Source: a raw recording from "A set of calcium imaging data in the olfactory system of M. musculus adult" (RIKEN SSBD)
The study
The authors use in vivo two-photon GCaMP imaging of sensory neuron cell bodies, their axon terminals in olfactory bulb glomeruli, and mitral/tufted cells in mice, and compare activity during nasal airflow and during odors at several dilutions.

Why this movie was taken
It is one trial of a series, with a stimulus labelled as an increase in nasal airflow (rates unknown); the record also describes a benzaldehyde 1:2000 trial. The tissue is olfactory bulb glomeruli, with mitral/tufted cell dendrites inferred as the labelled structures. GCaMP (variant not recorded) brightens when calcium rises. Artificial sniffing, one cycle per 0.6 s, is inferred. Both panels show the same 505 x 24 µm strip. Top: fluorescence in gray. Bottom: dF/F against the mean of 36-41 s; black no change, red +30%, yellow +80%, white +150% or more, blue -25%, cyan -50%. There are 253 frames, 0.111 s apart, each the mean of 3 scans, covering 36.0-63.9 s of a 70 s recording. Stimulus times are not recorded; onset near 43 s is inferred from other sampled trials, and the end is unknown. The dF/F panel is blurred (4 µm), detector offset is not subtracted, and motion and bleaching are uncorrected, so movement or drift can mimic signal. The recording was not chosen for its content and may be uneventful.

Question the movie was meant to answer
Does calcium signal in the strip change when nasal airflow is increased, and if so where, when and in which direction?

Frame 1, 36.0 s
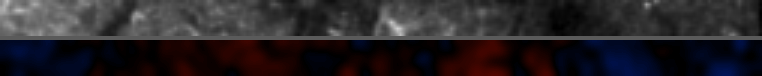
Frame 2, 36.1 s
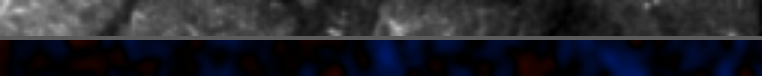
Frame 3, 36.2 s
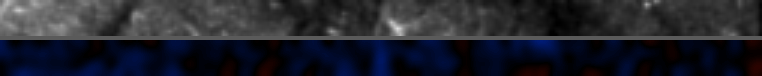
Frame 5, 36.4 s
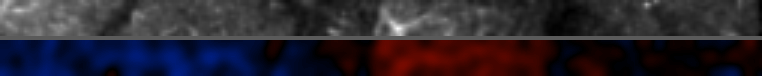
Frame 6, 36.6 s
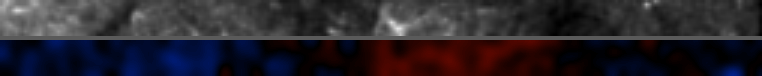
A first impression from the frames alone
Glomeruli keep fixed, nearly opposite sniff phases at rest and under strong drive. Seen: at rest the end domain peaks about 0.2 s after the block, and the domain across the gap peaks with the block or up to a frame before it. From 43.4 s the two driven domains rise together. The end domain turns up only at 43.8-44.0 s, when they are ebbing, and the same order returns in the second cycle (44.3-44.4 s). Established: glutamate input latency after inhalation differs between glomeruli. Inference: each glomerulus has its own timing, set by receptor-specific input or airway position, and stronger drive scales amplitude without shifting phase. Delayed inhibition or rebound from the block would be expected to change with the block's amplitude.

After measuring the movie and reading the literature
Glomeruli keep their sniff timing when airflow rises
In one recording, three neighbouring regions of a mouse's olfactory bulb pulsed at different moments of each artificial sniff, and their relative timing did not measurably change (within about 20 thousandths of a second) when nasal airflow was raised, although two of them pulsed twice as strongly.

What could not be tested comes first: there is no pump trace, no second airflow trial and no recording of the axon input, so the cause of the timing is open, and the result is 2 of 2 named pairs in 1 of 1 airflow movies.

In this strip, three domains beat with the artificial sniff, each at its own moment, with sharp peaks at 1.66-1.67 Hz. At rest the end domain lags the block by 225 ms and the domain across the gap leads it by 69 ms; in sustained airflow the values are 227 and 71 ms. Tested directly, the changes are +2 ms [-14,+18] and -2 ms [-24,+22], so shifts below about 20 ms are not excluded. Meanwhile block and cross rhythms more than double. At onset those two rise from 43.42 s; the end stays flat until 43.64 s and peaks at 43.86 s. The first reader's description holds, with two limits: 225 ms is 135 degrees, not antiphase, and the end is strongly driven for only about two cycles.

Against a general rule: the region left of the block shifts by -56 ms [-73,-42], perhaps by taking up block signal, and two further regions are too weak to judge. ROI quadrants differ by up to 60-70 ms within a domain.

Could processing have made it? Each frame averages three scans and the gray panel is smoothed in space; neither adds a lag that differs between domains. Movement is sub-pixel. Spill can create weak rhythms such as the mid domain's, but not the main plateaus with steps at borders.

The reader argued that inhibition from the block should change timing as the block brightens. Linear inhibition would not. Better evidence is that after airflow the block's rhythm falls below rest while the end keeps its own. That makes the block an unlikely pacemaker, without showing what sets the timing: receptor type, airway position, cell class or other inhibition.

The benzaldehyde trial has the same resting order (237 and -48 ms), but odor shifts timing: the end lag drifts from 241 to 302 ms and the mid domain changes phase by 167 ms. Fixed timing is therefore claimed for airflow only.

The record has no paper text. The experiment matches Iwata, Kiyonari and Imai 2017, cited in papers I read but not available to open. As I remember its abstract, airflow-driven oscillations are glomerulus-specific with phase invariant across airflow speed, and odors shift phase. The nearest opened paper, PMC7378796, shows sniff-phase preferences but not flow rate.

Verdict: real, and very probably the source paper's own conclusion. The drift within odor is the only less expected part, and one trial cannot carry it.

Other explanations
1. Delayed inhibition or rebound in the end domain from the block (about 10%). Against: amplitudes separate after airflow, and the end did not dip clearly when the block rose to 2.4x (lowest 0.94). The first reader's argument is weak, because linear inhibition keeps a fixed phase at any amplitude. Inhibition from unimaged neighbours is not excluded.
2. Different mitral/tufted mix or depth per domain (about 15%, can coexist). The two classes prefer different sniff phases (established; PMC7378796 describes diverging locking in anesthetized mice). Class is not resolvable here.
3. Movement (about 3%). Against: sub-pixel shifts, uniform plateaus. Registration of the right part fails in drive.
4. Crosstalk, out-of-focus light or aliasing (below 5% for the three main domains). The weak mid rhythm in airflow may be spill from the end domain. A 7.36 Hz heartbeat would alias to 1.67 Hz at this frame rate, but would have to be exactly that rate in both movies and grow with the stimulus.

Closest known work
Presumed source, not opened: Iwata et al. 2017 (no PMC text); remembered abstract states the same result in a population.
Nearest opened: PMC7378796 (passages): respiration-locked OSN and mitral/tufted calcium signals with preferred phases; cites Iwata for a phase advance with increased airflow frequency. Same: sniff-phase preference. Differs: brain state, not flow rate.
PMC13116878 (passages): reports Iwata and Carey: about 50% of glomeruli respond to airflow at OSN axons, 80% at mitral dendrites, with glomerulus-specific amplitudes. Phase not found in the passages.
PMC3027679 (passages): rat slow LFP modulation unchanged by flow rate without odor, while odor responses change. Same direction; not glomerulus-resolved.
PMC3398873 (passages): flow and frequency effects on odor-evoked glomerular dye signals; amplitude, not phase order.
PMC6597857 (passages): diverse latencies after single inhalations; clean-air responses rare.
Left as new against the opened papers: a two-pair, one-trial measurement. Against the presumed source: probably nothing.

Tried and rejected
Movement: not supported, sub-pixel with a working 2 px control. Duplicates, saturation: not a cause. Proportional amplitude scaling everywhere: rejected, end 1.2-fold, block 2.1, cross 2.4. 'Inhibition must change phase with amplitude': reasoning not accepted. My earlier precision of about 10 ms: withdrawn; the direct test gives about 20 ms. My earlier common 30 ms delay in drive: withdrawn, depends on the assumed clock. 'Block still beats after odor while the end stops': narrowed; block falls 0.064 -> 0.006 across the post windows and its phase moves. Waveform change in airflow: second harmonic stays 0.04-0.14 of the first at rest and in drive. Coherence as a control: uninformative, off-frequency values reach 0.79-0.87 with so few windows. First registration script failed on an argument.

